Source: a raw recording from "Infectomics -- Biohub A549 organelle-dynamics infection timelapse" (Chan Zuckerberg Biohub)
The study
Live human A549 lung adenocarcinoma cells carrying a fluorescent organelle reporter are filmed over time on Mantis, a label-free and light-sheet microscope, with or without flavivirus infection. With this marker, the listed conditions are uninfected control and dengue virus at MOI 5.

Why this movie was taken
It is one uninfected control field from well B3 (no virus or vehicle added), for comparison with infected wells. It was not chosen for its content and may be uneventful. Top panel: light-sheet fluorescence, green = TOMM20 (mitochondria), magenta = mCherry viral infection sensor. From general knowledge, not the record, such sensors are anchored in the endoplasmic reticulum and move into the nucleus when cut by the viral protease. Bottom panel: label-free phase of the same field, one plane. 125 frames, 10 min apart, 4 to 24.67 h after the other wells were infected (taking the archive's time as the first frame); 0.185 µm per pixel. Fluorescence is a projection that may not span the cells' whole depth, shown with gamma 0.7 and fixed contrast; the brightest parts can saturate. Bleaching, drift and focus are uncorrected. Fields of one well may overlap.

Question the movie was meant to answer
Without virus, how do the cells, their mitochondria and the sensor signal look and behave over about 20 h?

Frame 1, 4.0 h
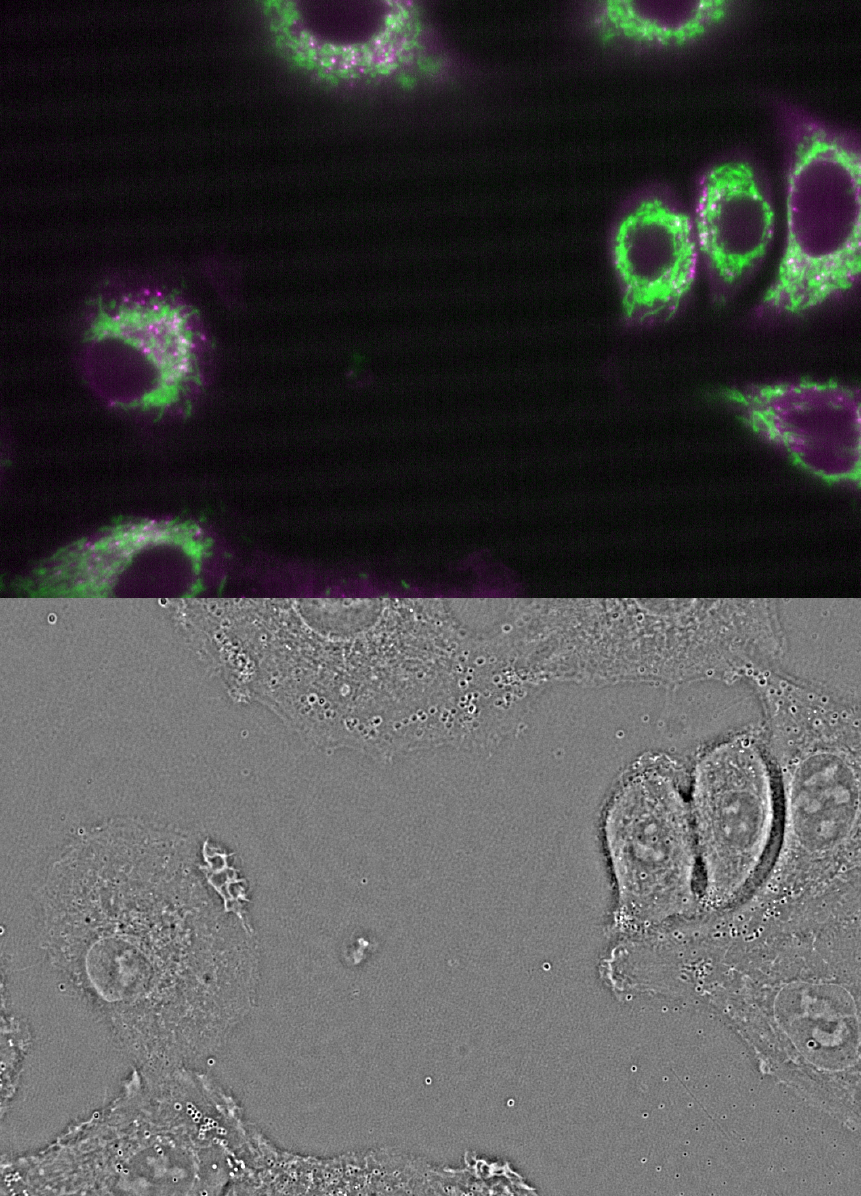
These are sparse A549 lung adenocarcinoma cells, epithelial cells that spread, crawl and divide on open substrate. TOMM20, part of the import gate in the outer mitochondrial membrane, outlines their mitochondria, which in mammalian cells are generally positioned by microtubule motors and reshaped by fusion and fission. The mCherry sensor is designed to report viral protease: cleavage should free it from the ER to enter the nucleus. With no virus here, the field sets the baseline for mitochondrial shape, cell behaviour and sensor background.

The cells look healthy and in interphase, with intact nuclei, clear nucleoli and broad, thin lamellae. Their mitochondria form dense perinuclear networks with short threads at the edges, leaving much of each lamella empty. The isolated cell holds its mitochondria in a crescent beside an off-centre nucleus, probably gathered around its microtubule-organizing centre. Two adjacent cells are compact and thick, with strong phase edges and tightly packed mitochondria; they may be daughters of a recent division that have not yet respread, though no division has been seen.

The sensor already shows a weak nuclear haze and bright perinuclear puncta. Without virus, the haze probably reflects leaky or uncleaved reporter, or out-of-focus signal, and the puncta perhaps aggregates or lysosomes. Faint nuclear signal alone therefore cannot indicate infection.

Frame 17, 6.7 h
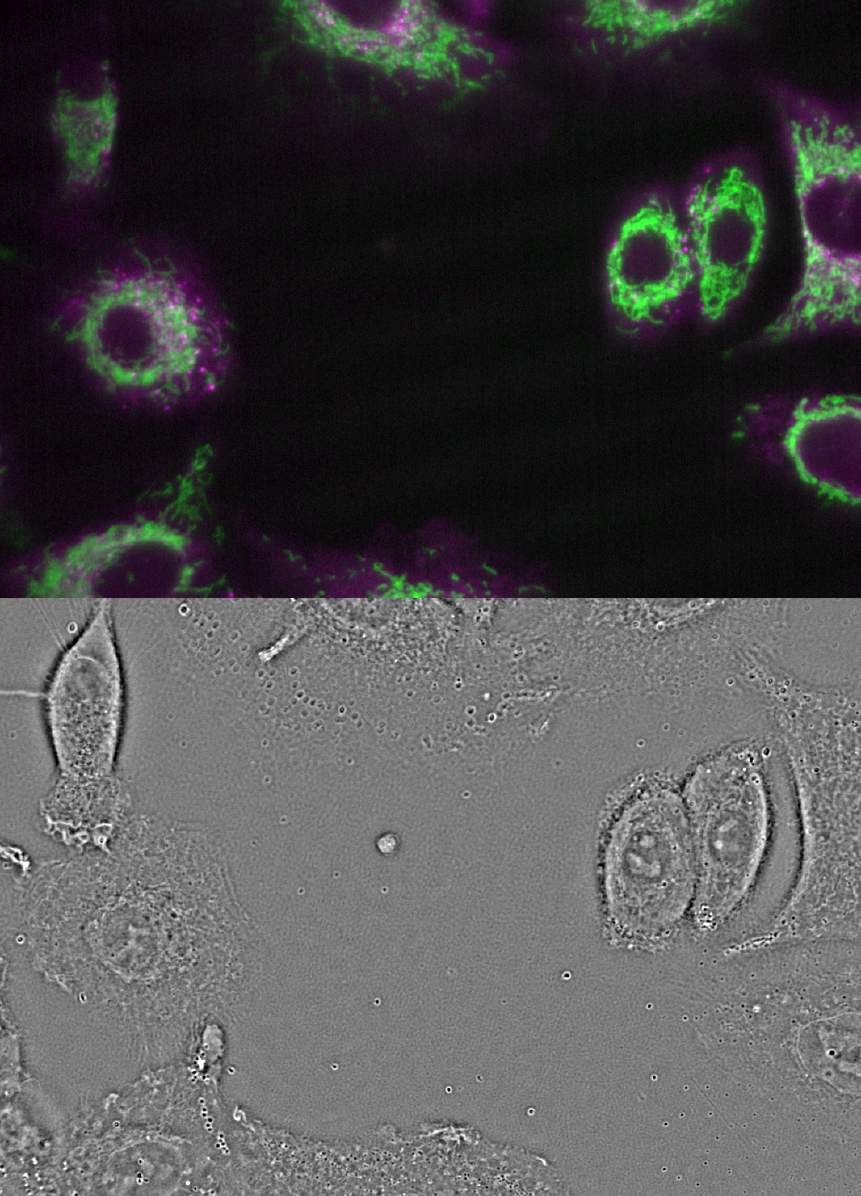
The cells are crawling and reorganizing internally, with no sign of injury. In the isolated cell, the mitochondrial crescent gradually closes into a ring as the nucleus moves toward the cell's centre. Microtubule motors and cytoskeletal forces on the nucleus probably drive this, so the crescent was a passing arrangement rather than a fixed polarity.

An elongated, thick cell enters above it within the last half hour, led by a ruffling front and trailing a thin fibre, probably a retraction fibre. Its front advances roughly 25–30 µm in that time, fast compared with its neighbours. Below, another cell sends mitochondria into a narrow protrusion, perhaps to supply ATP near its active edge. Beside the compact pair, the larger neighbour withdraws an arm that had curved around them.

The pair flattens only slightly and stays together, which weakens, but does not exclude, the recent-division idea. Sensor haze in nuclei remains weak, so the uninfected baseline holds.

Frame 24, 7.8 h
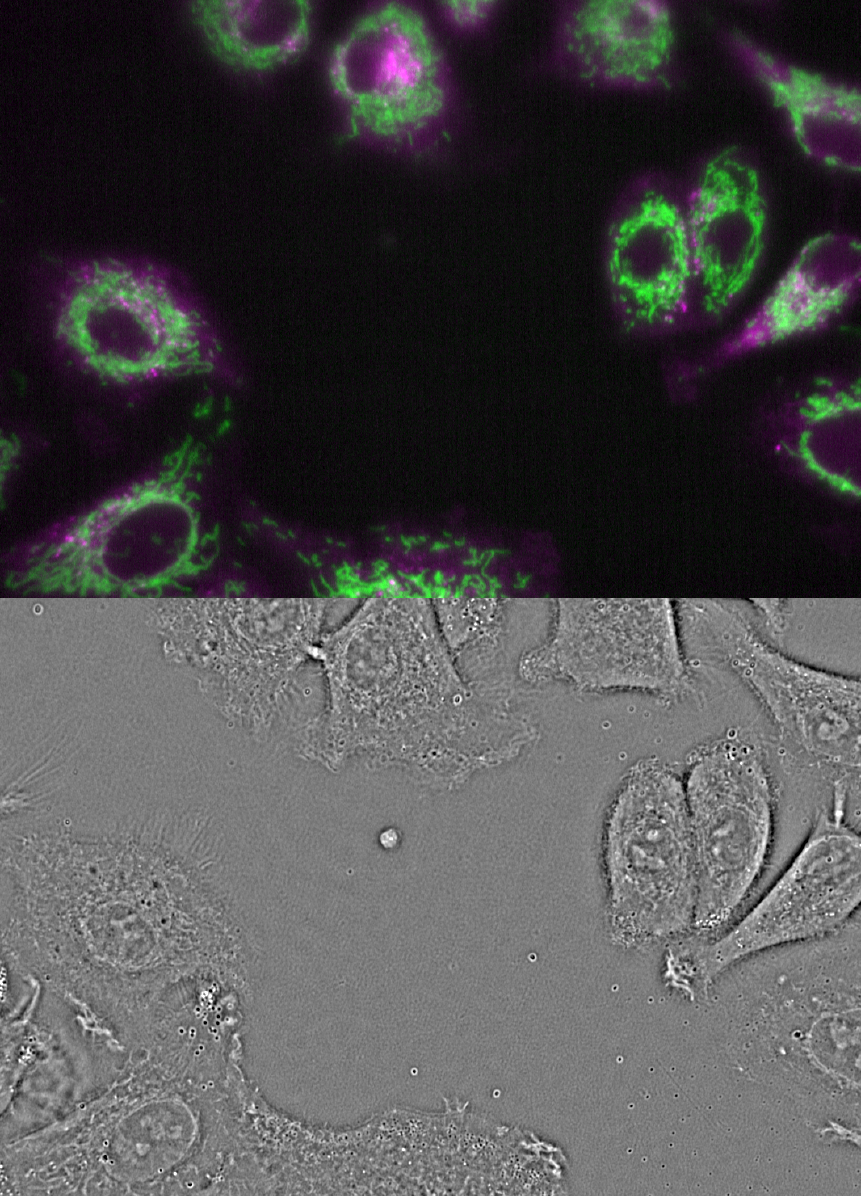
At least two cells divide in this interval, so the uninfected population is still proliferating. The larger neighbour of the compact pair pulls in its lamella within about 10 min. By 7.0 h it is round and its mitochondria fill the former nuclear space, consistent with nuclear envelope breakdown. By 7.2 h two cells occupy its place, and they then spread apart, still joined by a thin strand, perhaps a midbody bridge or retraction fibre. The arm withdrawal noted earlier was therefore probably the start of mitotic rounding.

The spread cell at the upper edge is one rounded cell at 7.2 h and two touching round cells at 7.3 h; by 7.8 h its daughters have re-formed lamellae and perinuclear mitochondria. A nearby cell rounds by 7.2 h and flattens again between 7.7 and 7.8 h, so it probably divides too, with cleavage and sister outside the field.

One upper daughter carries a bright sensor cluster beside its dark nucleus. The mother already held that cluster at 6.8–7.2 h, so this is probably unequally inherited ER or lysosomal material rather than protease activity. The thick cell that had come in above the isolated cell withdraws toward the left margin by 7.2 h. The compact pair stays unspread while the new daughters flatten within about half an hour, further weakening the recent-division idea.

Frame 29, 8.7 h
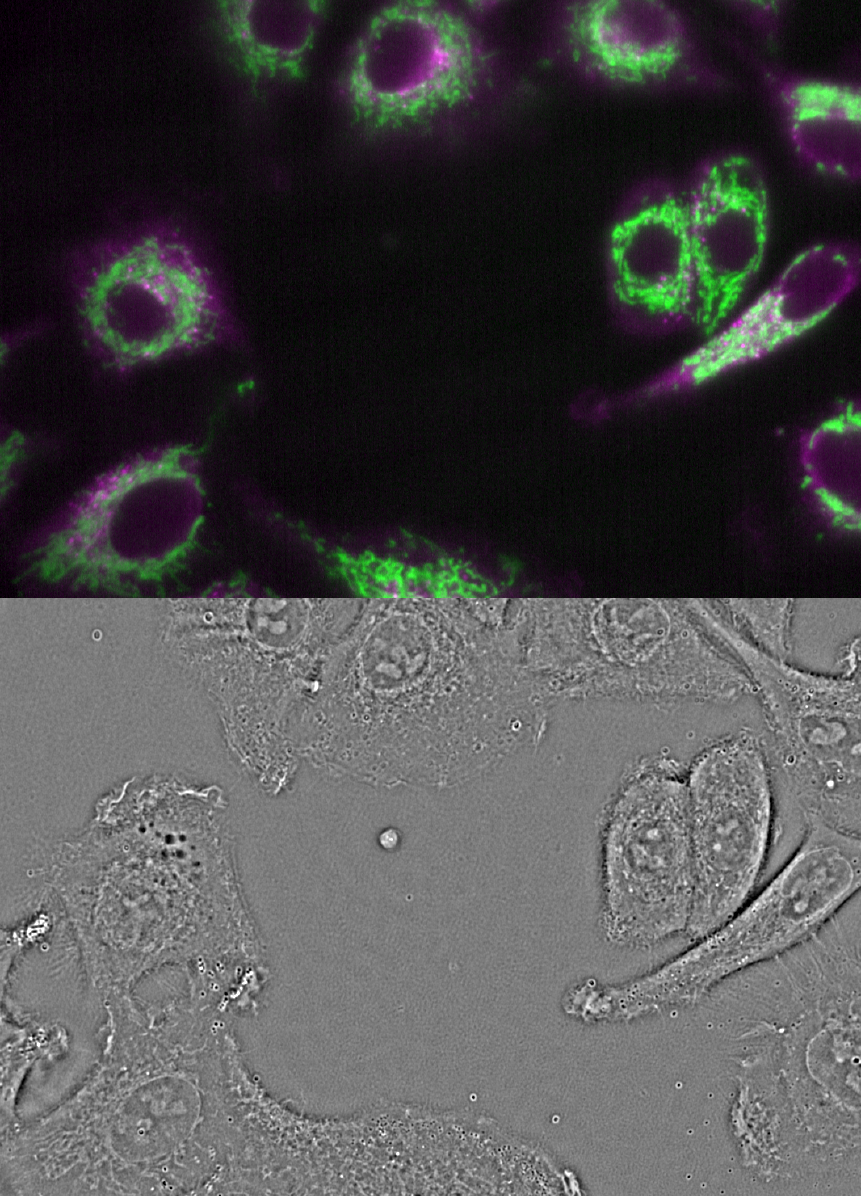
The cells are mostly interphase and migratory now, and the recently divided ones are rebuilding polarity. The elongated cell beside the compact pair, probably a daughter from the nearby division, drives a ruffling tip about 20 µm outward in 50 min, presumably by actin assembly. Sensor-labelled membrane, probably ER, extends into the narrow process, while the mitochondrial mass advances with it but stays roughly 20 µm behind the tip, ahead of the rear-placed nucleus. Cells along the upper edge flatten, and their nucleoli become clear. The daughter's sensor cluster settles beside the nucleus, which stays dark, arguing further against protease cleavage.

The isolated cell shifts its ruffling around its edge while its lower lamella thins and opens gaps. It already held small round vacuoles; at 8.3 h one about 4 µm wide appears near its upper ruffles, followed by a cluster of smaller ones. Macropinocytosis is likely, as A549 carries oncogenic KRAS, which is known to raise this uptake (PMC8771556), but uptake itself is unseen.

The lower cell's narrow protrusion loses most of its mitochondria, so their earlier entry was transient, weakening the sustained energy-supply idea. The compact pair remains unspread.

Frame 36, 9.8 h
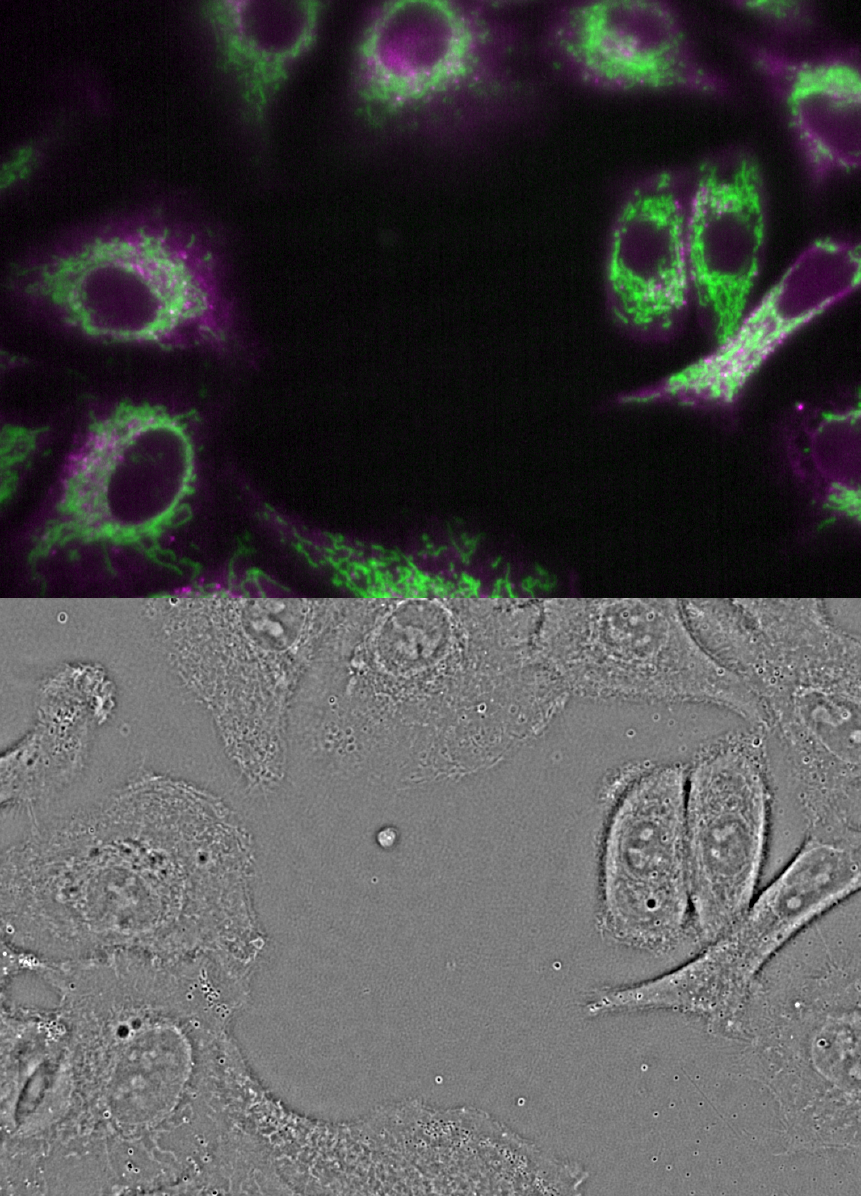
The cells shift from active extension to broader spreading. The isolated cell's ruffling becomes intermittent: it is nearly gone at 9.0 h, then returns along the upper and outer edges by 9.5–9.7 h. The cell also fills the gaps in its lower lamella and meets the cell below. Its vacuoles briefly enlarge, move inward, then shrink beside the nucleus, a sequence that fits maturing macropinosomes and strengthens that reading, though cargo uptake remains unseen.

The elongated cell's tip stops advancing at about 9.0 h and pulls back about 7 µm while its process widens and sends out a side lamella. The mitochondrial mass, which had followed the tip at a distance, also stalls by about 9.0 h, and only a few threads move farther toward the tip. Mitochondria therefore trail the extension, which does not show whether they help power it. In the lower cell, the last mitochondria leave the protrusion and the network closes around the nucleus.

From 9.3 h a cleft opens between the compact pair, suggesting weakening contact or contraction. A ruffling cell enters at the left after 9.3 h. The upper daughter's sensor cluster spreads and now overlaps its nucleus; the projection cannot separate this from true nuclear entry, and no virus is present.

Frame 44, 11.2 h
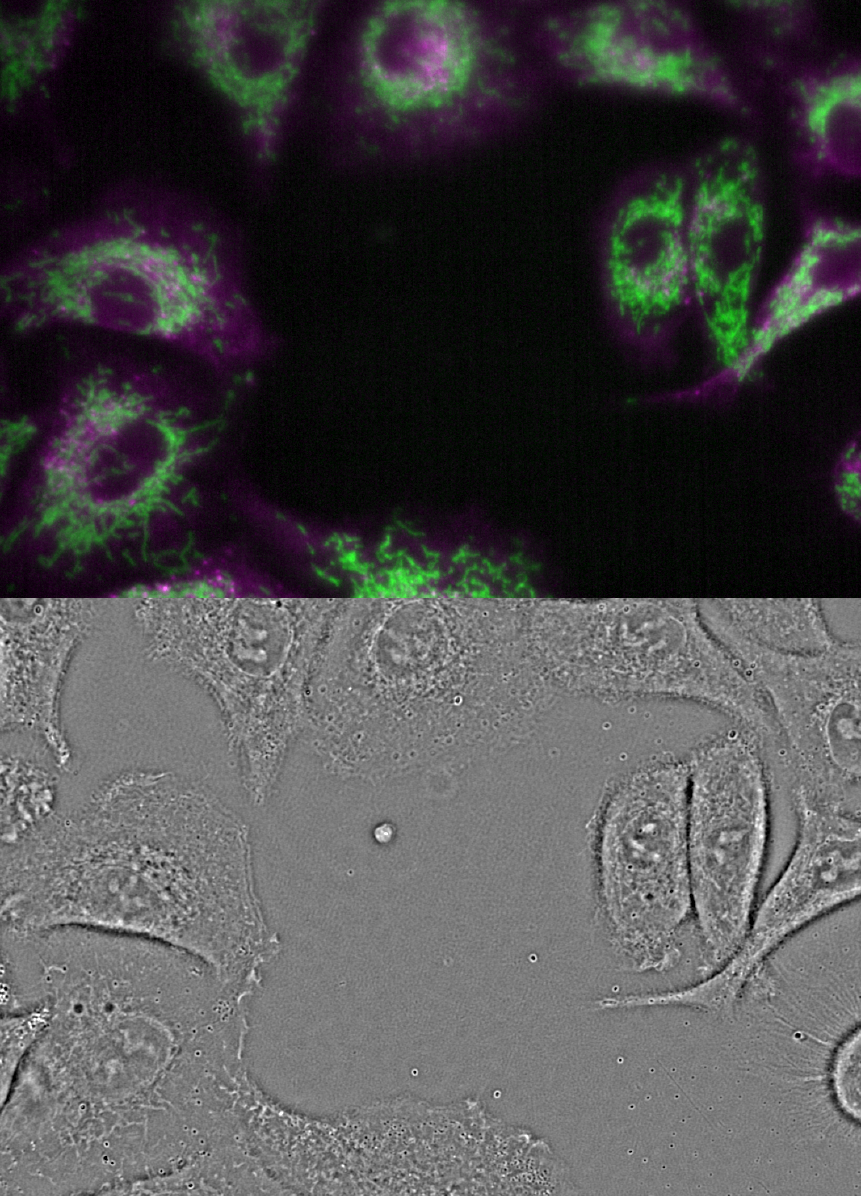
The cell at the right margin, previously flat, is rounding up, probably for mitosis. It withdraws its lamella mainly between 10.7 and 11.2 h, leaving radial retraction fibres on the substrate as its mitochondria draw into the shrinking body. The speed and symmetry fit mitotic rounding, but chromosomes and division are not seen, and detachment remains possible.

The elongated cell is turning its former front into a tail. Its tip stays anchored while the process narrows and mitochondria retreat toward the nucleus, leaving mostly sensor-labelled membrane, probably ER. Adhesion probably holds the tip while actomyosin draws the cytoplasm back.

After brief ruffling where they meet, the isolated cell and its lower neighbour form a sharp boundary by 10.3 h. The isolated cell's edge stays smooth and concave, suggesting contractile tension at the contact.

The compact pair remains unspread, although its left member extends a small lamella. In the upper daughter, mitochondria now also overlap the nucleus, favouring overlying material, perhaps with a focus shift, over sensor entry.

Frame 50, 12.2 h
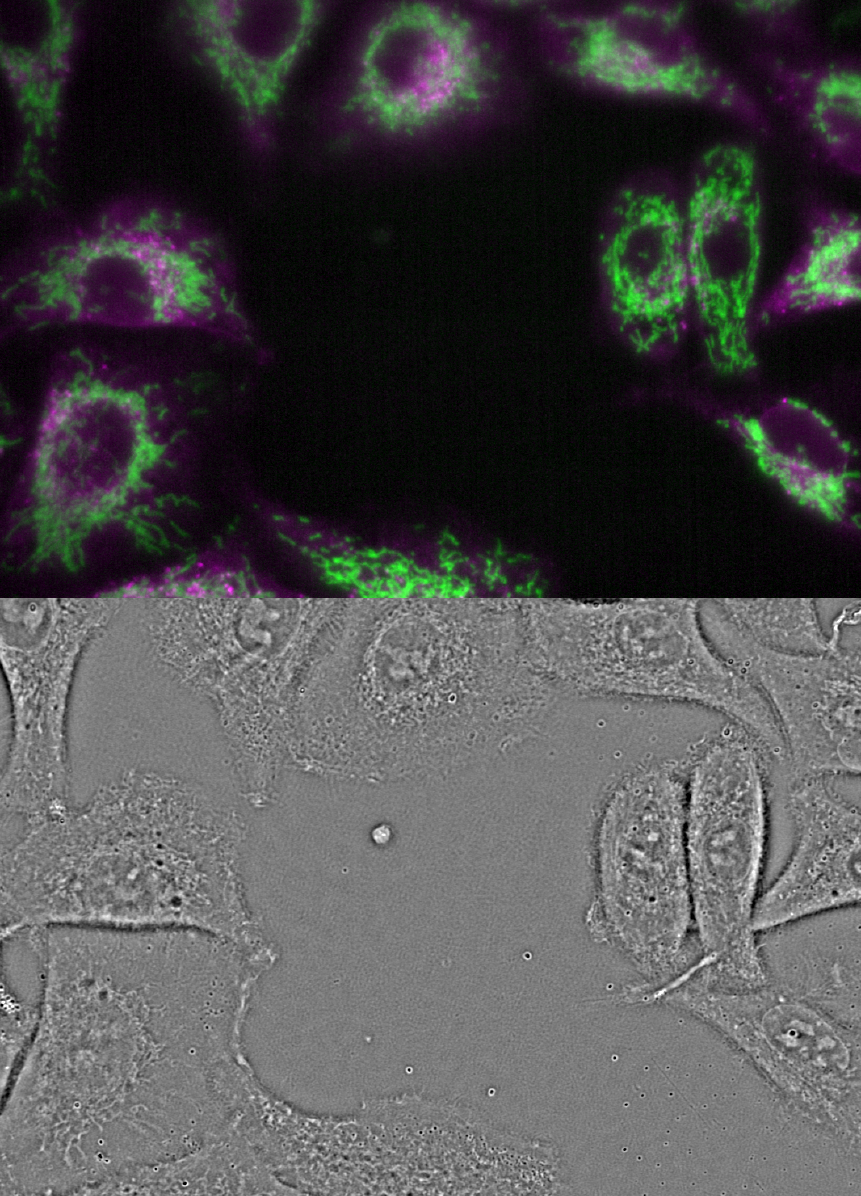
The cell at the right margin was almost certainly dividing, not detaching. It is still round at 11.3 h, but by 11.5 h a flattened cell with short radiating mitochondria occupies its place. This is probably one daughter, with its sister outside the field. Over the next 40 min it elongates toward the compact pair, its nucleoli become clear, and the sensor and mitochondria clear from over the nucleus to its rim. That fits reassembly of interphase architecture and is evidence that nuclear overlap here is transient without virus.

The elongated cell completes its front-to-tail switch: mitochondria leave first, then the body withdraws, leaving a thin strand under the pair that looks disconnected by 12.2 h, probably a torn or still-adherent tail.

From the upper left, a cell's tip reaches the isolated cell by about 11.5 h, and mitochondria follow later. The isolated cell's lower boundary straightens, suggesting more balanced tension. The upper daughter's nucleus darkens again beside its sensor cluster, further supporting overlying material.

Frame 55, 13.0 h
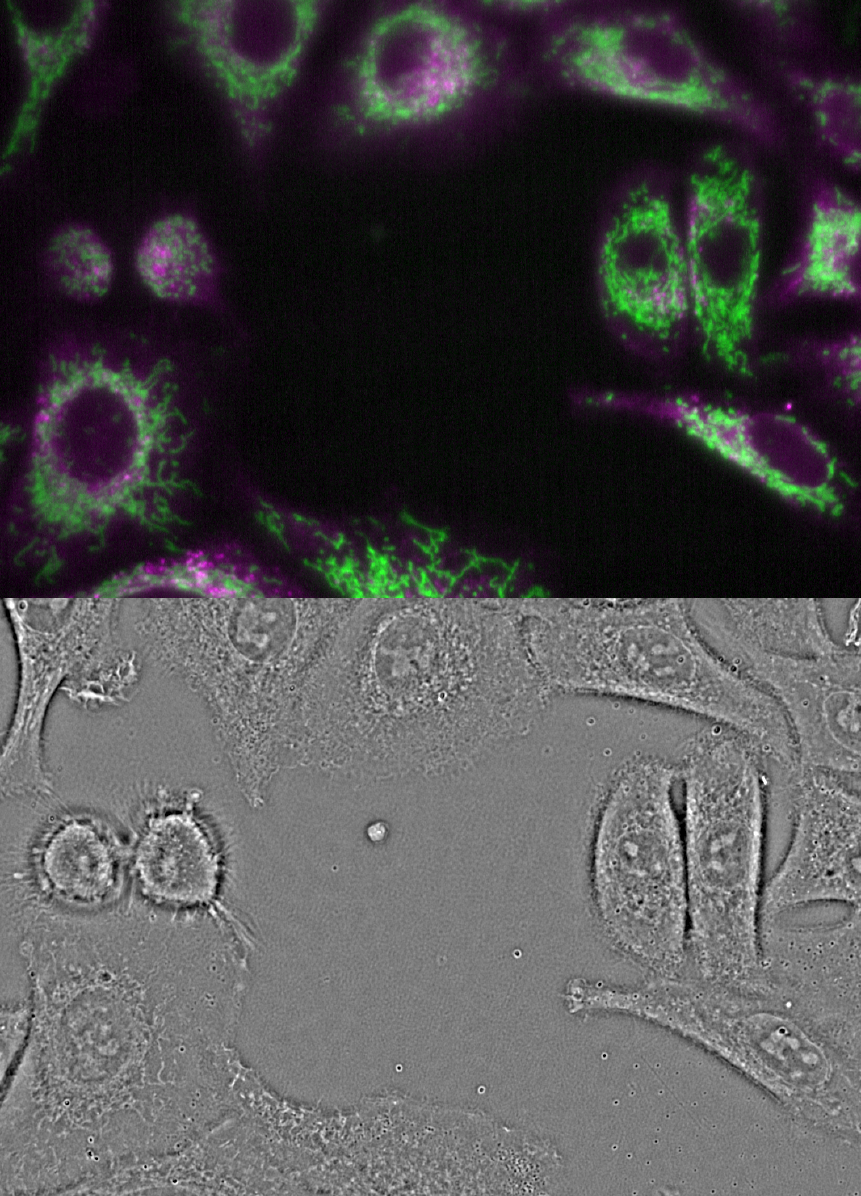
The isolated cell divides, and the interval captures most of its mitosis. It keeps its nucleus and broad lamella until 12.5 h, becomes thick by 12.7 h, and its mitochondria spread into the former nuclear space, consistent with envelope breakdown. At 12.8 h it is a dome with a dark central region that may be condensed chromosomes, although DNA is unlabelled. By 13.0 h two blebbing daughters sit side by side, joined by a narrow bridge, so cleavage took about 10 min or less. Both inherit mitochondria and sensor. Their mitochondria look granular, probably through the fission known to accompany mitosis, although rounding crowds the image. Retraction fibres still anchor the right daughter.

The newly spread cell below the pair extends its narrow process several micrometres, mostly by 12.5 h, then slows. Sensor-labelled membrane fills it, with only scattered mitochondria at first. The old tail strand disappears by 12.7 h, probably by detaching or recoiling. In the lower cell, overlying sensor and mitochondria clear from the nucleus, again favouring transient overlap.

